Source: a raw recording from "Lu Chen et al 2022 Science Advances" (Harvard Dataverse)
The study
Six awake, head-fixed mice were filmed with a miniscope over barrel cortex and a behaviour camera while air, heat or von Frey filaments were applied to the face, with whiskers full or removed (six sessions each). A separate fibre photometry set used the same stimuli. The authors' code scores stimuli, whisking and wiping.

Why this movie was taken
It is one routine session of that collection: C57 mouse c2h3 on a wheel, whiskers trimmed off, with innocuous hand-delivered air puffs (up to 1 s) to the whisker pad every 20-30 s. Puff times were not deposited. Synapsin-GCaMP6f reports calcium in layer 2/3 around the C2 barrel (one-photon). Large left panel: smoothed local dF/F, brighter = more calcium, broad background changes subtracted; black = each pixel's 30th percentile, white = +4.9%. Vessel outlines there can come from motion or blood volume. Top right: raw fluorescence, half size. Bottom right: the mouse; the tool or a fingertip may enter. The 160 frames are 0.2 s each (means of 4 at 20 Hz), covering 117-149 s of an 11-min recording, chosen without regard to content. Brain panels are rigidly motion-corrected. Whisk cycles are not resolved, camera sync is approximate and pixel size is unknown.

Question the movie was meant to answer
Does calcium activity in this field change around air puffs or the mouse's movements when the whiskers are trimmed, and if so where and when?

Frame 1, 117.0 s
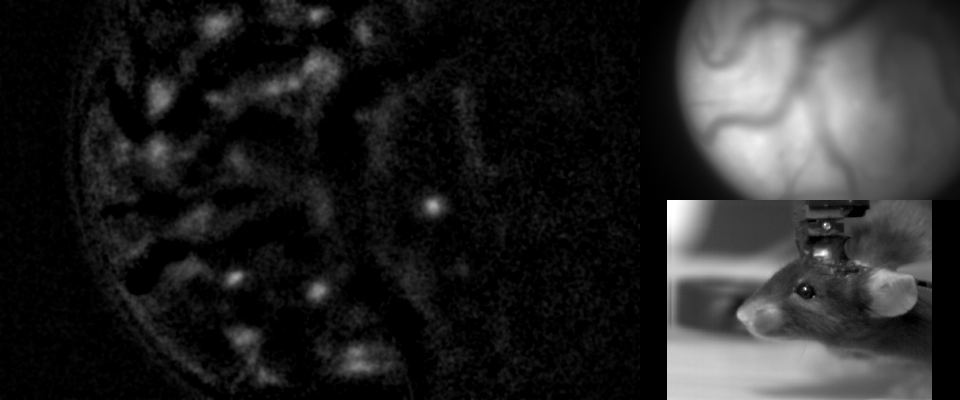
Layer 2/3 neurons around the C2 barrel are sparsely and unevenly active, with only a few compact, cell-sized calcium signals above a quiet field. The clearest lies alone beyond the large branching vessel and a few others sit on its opposite side, all well short of the +4.9% ceiling. Broader patches probably mix out-of-focus cells and neuropil, and bands that follow vessels may reflect blood volume or motion.

In this system, bending a whisker or facial hair opens mechanosensitive channels in trigeminal afferent endings. Their spikes pass through the brainstem and thalamus to layer 4 barrels, then up to layer 2/3, where firing is typically sparse. Spiking admits calcium, which GCaMP6f in synapsin-expressing neurons reports over tenths of a second, so the signal outlasts the spikes. Movement and arousal also reach these cells through motor and neuromodulatory inputs.

Trimming removes the whisker shafts that act as levers but should leave the follicles, fur and skin innervated. The experiment therefore asks whether an air puff, or the mouse's own movement, can still recruit this network. The mouse is awake, its eye open, with no tool or fingertip near its face. Its forelimb is smeared by motion, so it is probably already walking, and this frame should not be taken as a resting baseline.

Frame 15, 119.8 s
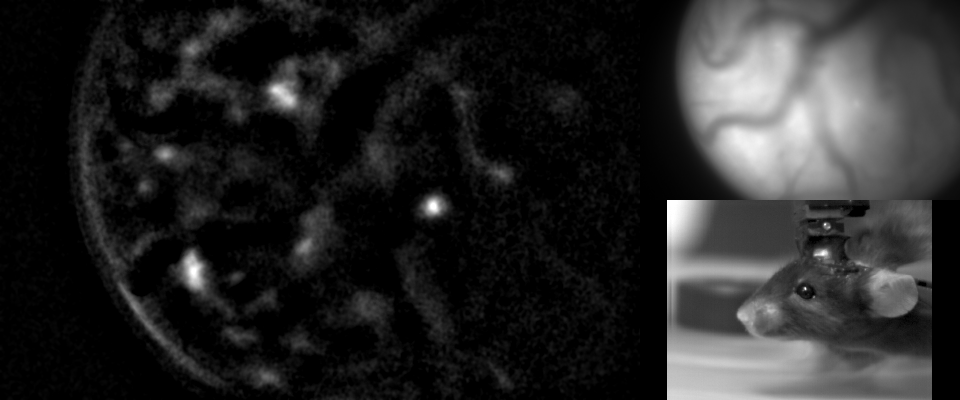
Walking is the main behaviour here, and a new, scattered set of layer 2/3 neurons is recruited as the mouse restarts. The mouse walks at 117.0-117.4 s, pauses with a forepaw planted until about 118.2 s, then walks on through 119.8 s. A patch on the near side of the large vessel strengthens from 118.2-118.4 s, a site near the window's edge switches on at 118.6 s, and the lone cell beyond the vessel, which dipped during the pause, climbs to a peak near 119.0 s and is still high at 119.8 s. Two compact cells active at the start fade instead. This fast rise and slow fade fits short spike bursts outlasted by GCaMP6f.

No tool or fingertip is near the face, although a puff itself would be invisible. Recruitment within a few tenths of a second of the restart makes locomotion, with the whisking and arousal that usually accompany it, the likeliest drive, though sync is approximate and this is one restart. In other mice, about a third of layer 2/3 barrel-cortex neurons increase activity at running onset without touch (PMC6565743). The window rim and a vessel-following band brighten too, suggesting some brain motion or blood-volume change; the compact spots, unevenly timed and away from those edges, are more likely neuronal.

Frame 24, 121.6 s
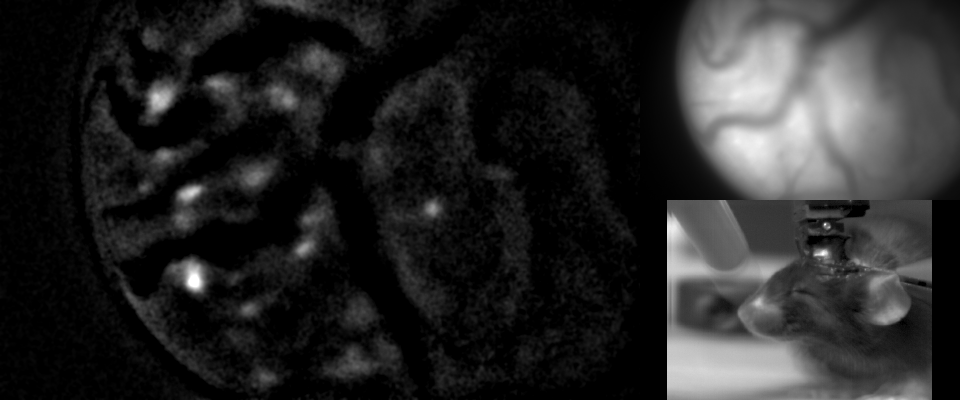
The walking mouse now mounts a whole-face defensive reaction, probably to the first air puff in this stretch. The tool enters at 120.6-120.8 s with the eye open and is over the snout by 121.2 s; by 121.4 s the eye is shut, the whisker pad bulges and the ear has turned, and the eye remains shut at 121.6 s. Lid closure this fast fits a trigeminal blink reflex through the brainstem, needing no cortex or whisker shafts, though the looming tool could also trigger it.

The local calcium panel shows no clear matching surge, but it subtracts broad changes. Raw fluorescence brightens by about 3-5% across the tissue beyond the large vessel as the tool reaches the face and the eye shuts, with little change on the near side. That may be a broad, shallow calcium response, although small optical shifts are hard to exclude.

Among single sites, a pair between the vessel branches strengthens from 120.4 s, before the tool, so walking is a likelier drive than the puff. The site near the edge stays high, while the lone cell fades as its calcium clears. One site near the upper vessel brightens further from 121.2 s, a possible early response. By 121.6 s the vessels begin to darken against the tissue.

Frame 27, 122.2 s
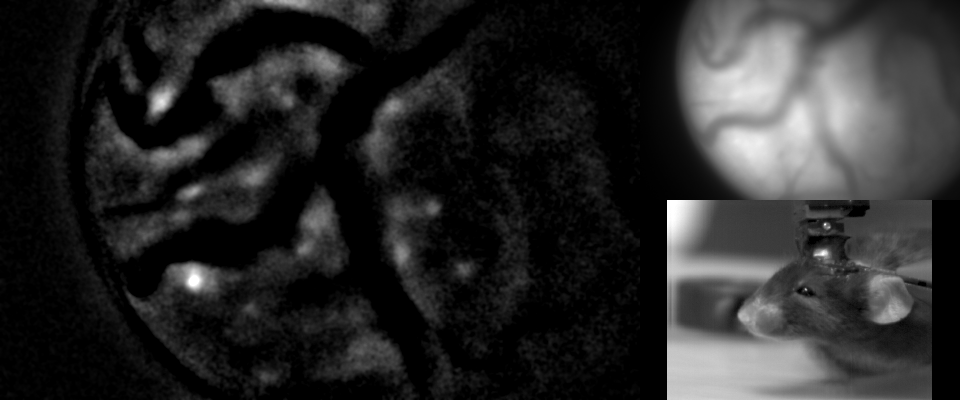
The cortical vessels darken and begin to widen just after the facial stimulus, and this vascular response now dominates the field. From 121.6 s the vessels lose brightness faster than the tissue between them, while raw fluorescence falls across the field instead of rising. Blood filling dilating vessels absorbs light in this way. The glow that appears on both banks and between the branches is therefore largely contrast left when the broad background is subtracted, and is poor evidence for a neuropil surge. Blood-vessel dilation is known to lower fluorescence from nearby tissue even with an activity-independent fluorophore (PMC12119086).

Against this, the compact pair between the branches fades. By 122.2 s two small sites have appeared beyond the vessel near the fading lone cell; these may be newly recruited neurons, the one away from the vessel bank more securely. The site near the edge stays bright, so it does not track the stimulus.

The tool overlaps the snout at 121.8 s with the eye open, then withdraws as the lid half closes at 122.0 s and reopens by 122.2 s. The puff may therefore have come later than I suggested, or the tool may have touched the face; surviving skin and follicle afferents could carry either. The mouse keeps stepping throughout.

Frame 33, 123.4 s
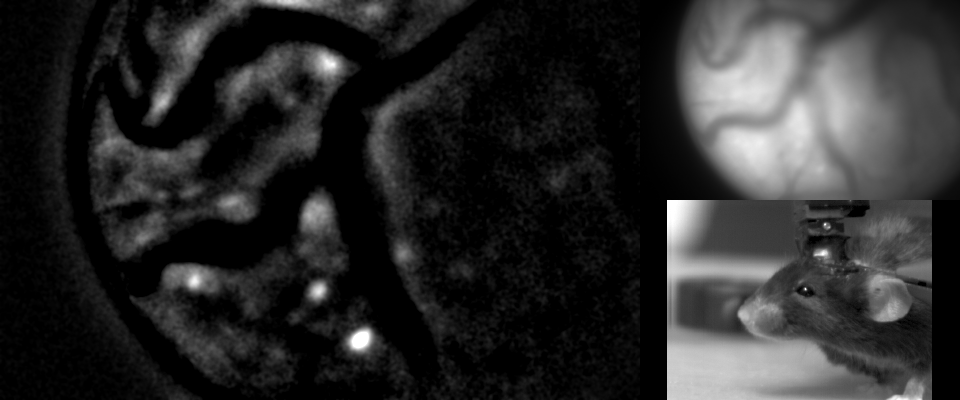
Two layer 2/3 neurons are recruited one after the other in the wedge beside the large vessel's lower branch, as the mouse stops walking. The first condenses out of a diffuse patch at 122.4-122.6 s and climbs to the display ceiling by about 123.0 s; its neighbour becomes clear at 123.0 s and is still brightening at 123.4 s. Such climbs suggest repeated spiking, with calcium accumulating faster than it is cleared.

The first cell begins within about a second of lid closure and only a few tenths of a second after the tool left the snout. Because the puff time is unknown, a stimulus-driven response remains possible; the neighbour's later start fits recurrent, arousal or stopping-related input better. The mouse rearranges its posture at 122.6-122.8 s, plants a forepaw and is still from about 123.2 s, eye open.

The small sites beyond the vessel fade, and the edge site begins to dim. Vessel darkening peaks near 123.0 s, when the vessels are deepest and widest and raw fluorescence is about 5% below its level at lid closure, then starts to reverse. This continuing response about 1.5 s after the blink fits vessel dilation better than a brief flinch or a brain shift.

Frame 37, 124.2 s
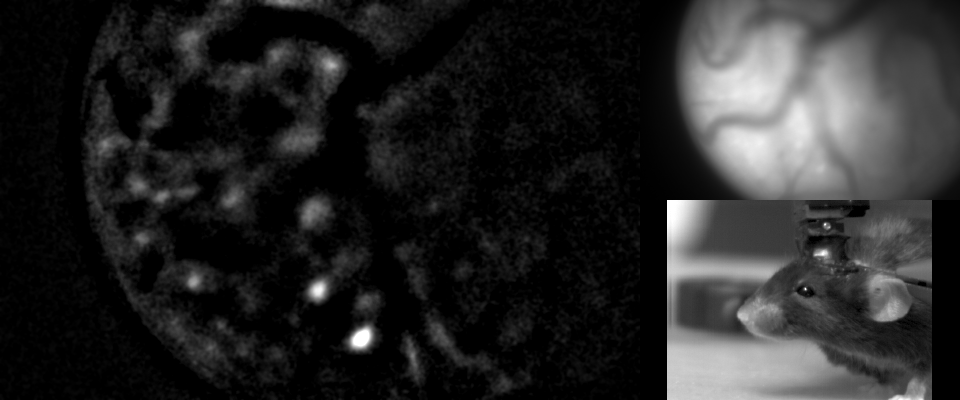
The vascular response reverses while a few layer 2/3 neurons hold their calcium. The glow along the vessel banks and between the branches fades, fastest after 123.8 s, as the vessels regain brightness. Over the same time raw fluorescence rises again by about 3% across the field. Tissue fluorescence recovering while the glow drains argues against waning neuropil calcium as the main cause; vessels narrowing and absorbing less light explain both. The new thin streaks along the lower branch follow the vessel, so they are more likely vascular or motion than neuronal.

The ceiling-bright wedge neuron stays saturated, hiding any further rise or decay, while its neighbour peaks near 123.8 s and begins to fade by 124.2 s. Several small sites near the window's edge sharpen from 123.6 s; some may be newly active, others merely unmasked. The mouse has stopped walking and holds still, eye open and forepaw in place, with no tool nearby, so ongoing movement is not needed to keep calcium high in the wedge cells.

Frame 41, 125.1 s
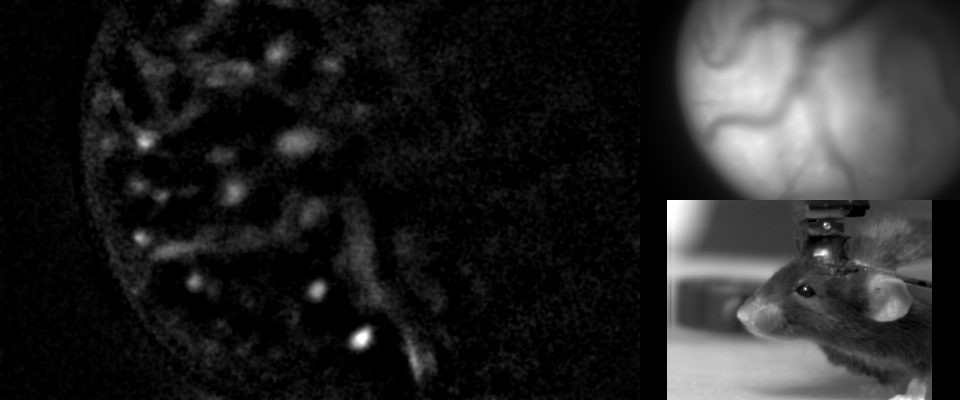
The layer 2/3 network keeps returning toward quiet, with calcium clearing from the late-recruited wedge neurons. The neighbour fades steadily after 124.4 s, and the brightest cell loses some of its saturation by 125.1 s, so their spiking has probably slowed or stopped. The site just inside the branch point also decays, while a compact site near the window's edge brightens from 124.6 s and a cell between the branches holds its signal. The cells are therefore on separate time courses, not following one shared decay.

The vessels reverse sign: the lower branch glows from 124.6 s, then the side branch by 124.8 s, where both had been dark. These are not neurons. Raw fluorescence stops recovering near 124.6 s and starts to sink across the field, while the vessels now look brighter against the tissue than before the stimulus. Blood volume settling below its walking level, about 1.5-2 s after the mouse stopped, fits this; fading neuropil calcium or a slow focus shift could add to it. The mouse is still, eye open and no tool nearby, but vessel tone lags behaviour by seconds, so the end of walking remains a plausible cause.

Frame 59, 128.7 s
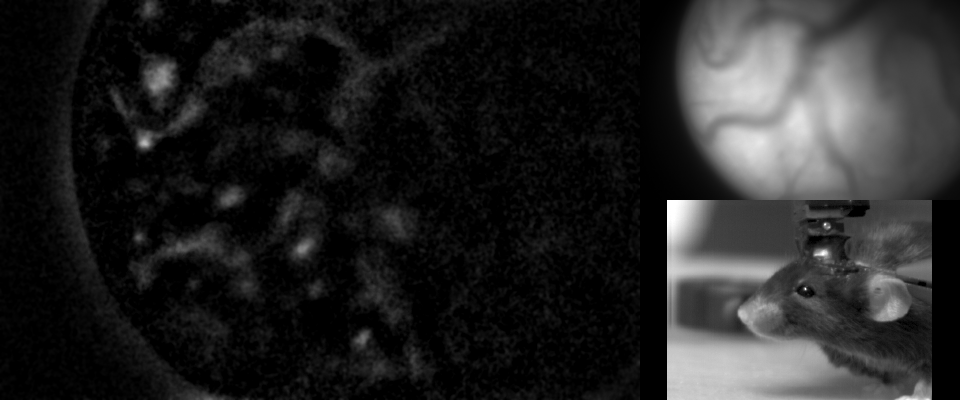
Layer 2/3 activity passes from one small set of neurons to another with no visible stimulus. The cell between the branches that had been holding its signal climbs to a peak near 126.3 s, then fades over more than 2 s. GCaMP6f usually clears a brief burst faster than that, so its spiking probably dwindled rather than stopped. The compact site at the vessel bend near the window's edge peaks at about the same time, while both wedge neurons keep decaying. The mouse is otherwise still, but it makes a small snout, lid and back movement at 127.9-128.5 s. A compact site beside the side branch switches on with it, at 128.3-128.5 s, and a broader patch by the upper vessel loop strengthens. This may be movement- or arousal-related recruitment, though one coincidence cannot establish it; ongoing recurrent activity is the likelier drive for the earlier cells.

The vessel glow spreads to the upper arc by 126.3 s, dips around 128.1-128.5 s with the twitch and recovers in part by 128.7 s. A brief dilation or a small brain shift could do this, and the growing glow outside the window rim keeps slow brain or focus drift possible.

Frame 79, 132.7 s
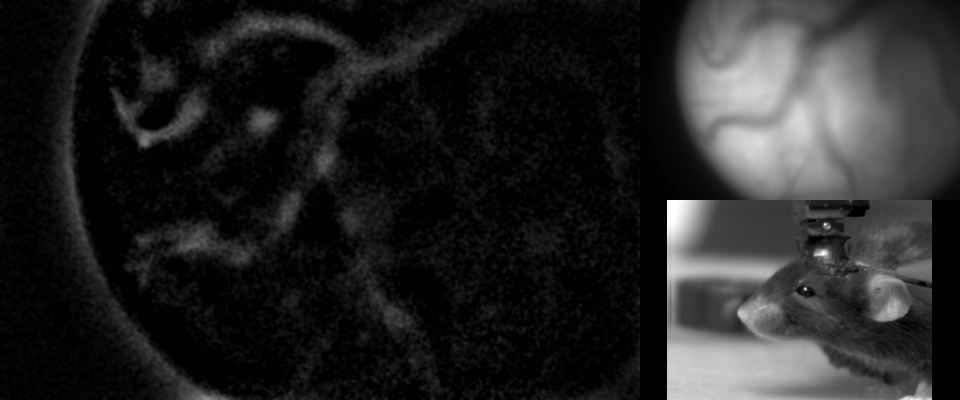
Layer 2/3 settles into its quietest state so far, then one new neuron is recruited. The compact cells between the branches and beside the side branch dim from 128.7 s and are faint or gone by about 131.3 s. The patch by the upper vessel loop also fades gradually, so these cells have probably stopped or greatly slowed their spiking. Against this quiet, a cell-sized signal builds from about 131 s in the tissue under the upper arc, clear of the vessels; it is distinct by 132.1 s and brighter and more compact at 132.7 s. The mouse keeps still, eye open with no tool near its face, so spontaneous recurrent input or an unseen change in arousal is the likelier drive. Raw fluorescence reaches its lowest level near 132.3 s, consistent with a quiet network after walking stopped.

The vessel outlines strengthen by 129.9 s, largely collapse by 130.7 s, return at 131.3 s and wax again by 132.7 s. These swings take about 1.4-2.2 s, and the whole field brightens and dims with them, as rhythmic changes in blood volume would do. They look slow for a mouse's breathing, though sampling at five frames per second could disguise a faster rhythm, and small focus shifts remain possible.

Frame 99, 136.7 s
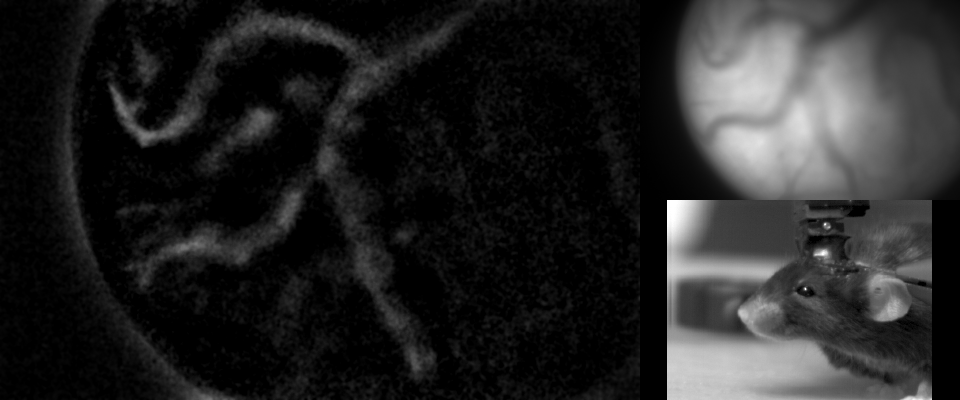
Layer 2/3 continues its sparse turnover, with single neurons taking turns rather than firing together. The cell under the upper arc climbs to a peak near 134.1 s, then declines over about 2 s, slow enough to suggest that its spiking tapers off. Around its peak, small sites appear beside the side branch and along the lower branch and weaken by about 135.3 s. Another then stands out beyond the lower branch at 135.3 s and is nearly gone by 136.7 s. These brief, compact signals are probably short spike bursts, though those touching vessels are less secure. The mouse stays still, eye open and no tool near its face, apart from slight snout movement at 133.5-133.9 s. The arc cell had been climbing well before that, so this looks mainly like ongoing activity without an obvious trigger.

The vessel outlines fade at 133.3 s, strengthen by 135.3 s, dip at 136.1 s and return strongly at 136.7 s. The streak now trailing from the arc cell strengthens with them, so it is more likely a small vessel or focus shift than a spread of neuronal activity.

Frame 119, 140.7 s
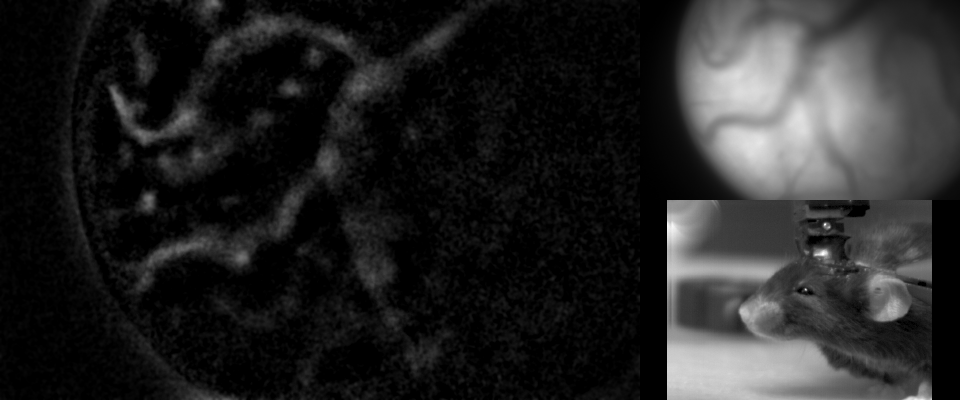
Layer 2/3 enters a denser bout of turnover, with several neurons recruited in close succession rather than singly. A cell beneath the upper arc condenses by 137.3 s. By 138.1 s it is joined by a compact cell in the wedge, one near the window's edge and a spot touching the arc's outer limb, which is less secure. A second cell under the arc and small sites between the branches follow by 139.3 s. Most then fade, the wedge cell first, while the edge cell outlasts it, so their spiking probably stops at different times.

The mouse's body holds still throughout the rise, so loosely shared recurrent or arousal input is the likelier drive. Its face is not fully quiet: the snout moves slightly at 137.7 and 138.5 s and the lid shifts at 138.9-139.5 s, leaving the eye a little narrowed, while raw fluorescence brightens by about 3% across the field from 138.5 to 140 s. Together these suggest a small rise in arousal, although recruitment had begun before the lid moved. The tool first appears at 140.7 s, too late to explain any of it.

The streak by the arc thins by 138.1 s while the vessels stay strong, weakening my vessel or focus explanation; fading neuropil or out-of-focus cells may contribute.

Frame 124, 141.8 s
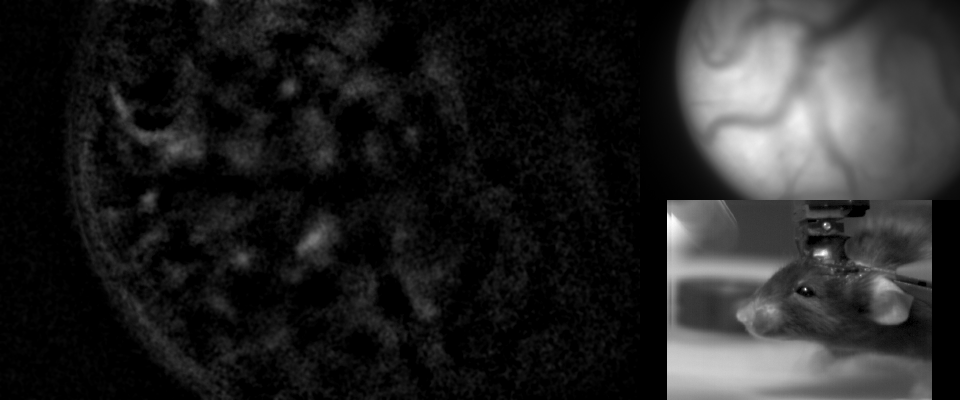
The second facial stimulus evokes another defensive reaction and sets the mouse walking, and this time a layer 2/3 neuron at the apex of the wedge is recruited during it. The tool enters by 140.9 s, and the mouse narrows its eye at 141.2 s, shuts it with the ear turned at 141.4 s, then reopens it by 141.6 s while the tool is still over the snout. Its forelimbs start to move at 141.2-141.4 s, and by 141.8 s the tool has withdrawn and the mouse is walking.

The apex cell emerges at 141.2 s and brightens through 141.8 s, and a site below the upper vessel loop rises from 141.4 s, both earlier relative to the flinch than the wedge cells after the first stimulus. Raw fluorescence also climbs by about 4% over much of the field by 141.8 s, a broad rise that the local panel subtracts. Surviving skin or follicle afferents could drive these changes, but so could flinch, arousal or the start of walking, because puff time is unknown and sync is approximate. The cells under the arc and near the edge were already active.

The vessel glow collapses, one-sidedly at first, and the rim doubles; the vessels themselves barely shift, so a beginning vascular response is at least as likely as brain displacement. The spot touching the side branch dims along with its vessel, so it is not secure as a neuron.

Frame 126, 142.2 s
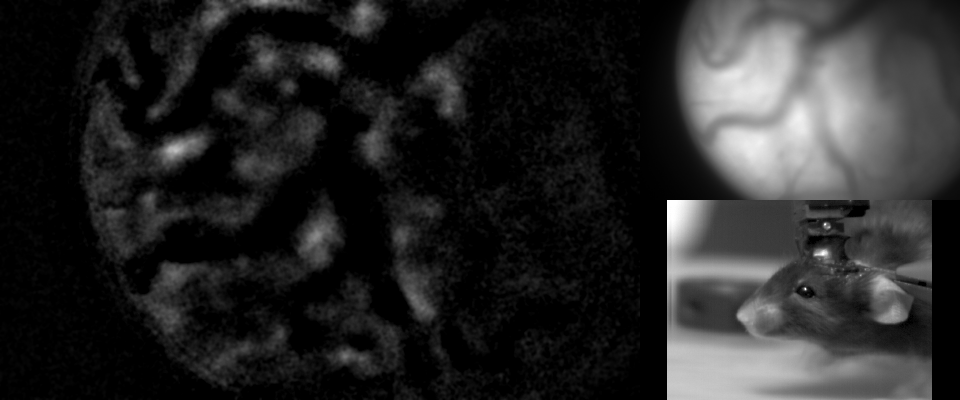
The cortical vessels darken again just after the facial stimulus, repeating the vascular response seen after the first. From 142.0 s, and more strongly by 142.2 s, the vessels dim while signal appears to grow along their banks, between the branches and beyond the large vessel. The onset, under a second after lid closure, matches the first episode and points to a stimulus- or movement-linked dilation. This time a broad rise precedes it: raw fluorescence has climbed about 5% since just before the flinch, peaking at 142.0-142.2 s, so some shared calcium probably underlies the glow.

The cell-sized patch below the upper vessel loop brightens most, so a neuron there is probably recruited on top of the shared change. The apex wedge neuron keeps brightening. The edge cell holds only modest contrast within the growing glow, and the spot touching the side branch vanishes into the darkening vessel, so it was probably vascular.

The mouse is walking with its eye open, its forelimb moving beneath its chest, so reafference or arousal cannot be separated from a delayed sensory response.

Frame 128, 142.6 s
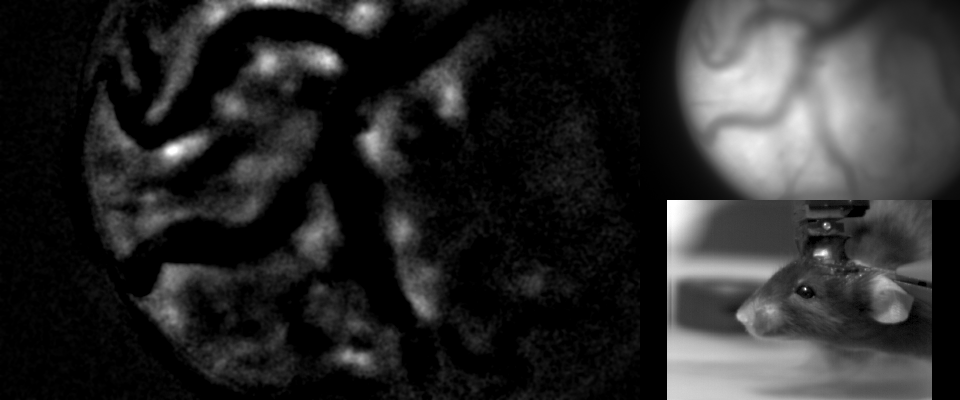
The vascular response approaches its peak while compact layer 2/3 signals climb through it. Two sites inside the upper arc near the branch point, the patch below the vessel loop and a site on the far bank of the large vessel all brighten steadily through 142.6 s. A smaller one along the lower branch and a faint spot well beyond the vessel also strengthen, so several neurons are probably recruited together over tenths of a second. The apex wedge neuron gains only a little more signal and is close to its peak.

Vessels darken along their whole length and widen by about a tenth, with almost no sideways displacement, and raw fluorescence dips by about 1% even as the banks seem to brighten. Darker and wider vessels fit dilation better than a focus change, which would blur them. The glow on the banks is therefore partly subtraction contrast and could inflate sites there, although the compact sites brighten in raw fluorescence too while the field around them dims.

The mouse keeps walking with its eye open and no tool nearby. Locomotion or arousal input could therefore drive the recruitment, although a delayed sensory response remains possible.

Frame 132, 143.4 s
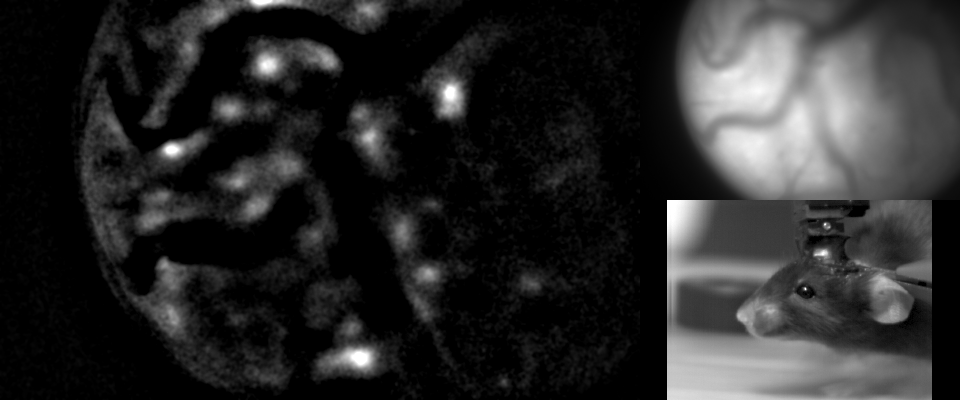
Layer 2/3 shows its strongest single-cell calcium so far as the vascular response turns and the mouse walks on. Vessel darkening peaks around 142.8 s, then recedes, yet a cell beyond the large vessel, one beneath the upper arc and one deep in the wedge near the window's rim keep climbing. The deep wedge cell reaches the display ceiling by 143.4 s, a small neighbour appears beside it at 143.2 s, and compact sites emerge on the far bank and between the branches. Meanwhile the site at the branch point and the patch at the wedge's apex fade. These opposite courses argue against one motion or blood-volume artefact and favour repeated spiking in selected cells.

Raw fluorescence also begins a steep climb across the field after 143.0 s, gaining about 3% by 143.4 s. Less absorption by recovering vessels may contribute, but the level already exceeds that before the dip, so broad calcium is probably rising rather than waning.

Strong single-cell signals again come about 2 s after lid closure, as after the first stimulus. That is late for direct trigeminal drive. The mouse stopped walking then and is walking now, so locomotion alone does not explain both; arousal or recurrent input is a candidate for the shared timing.

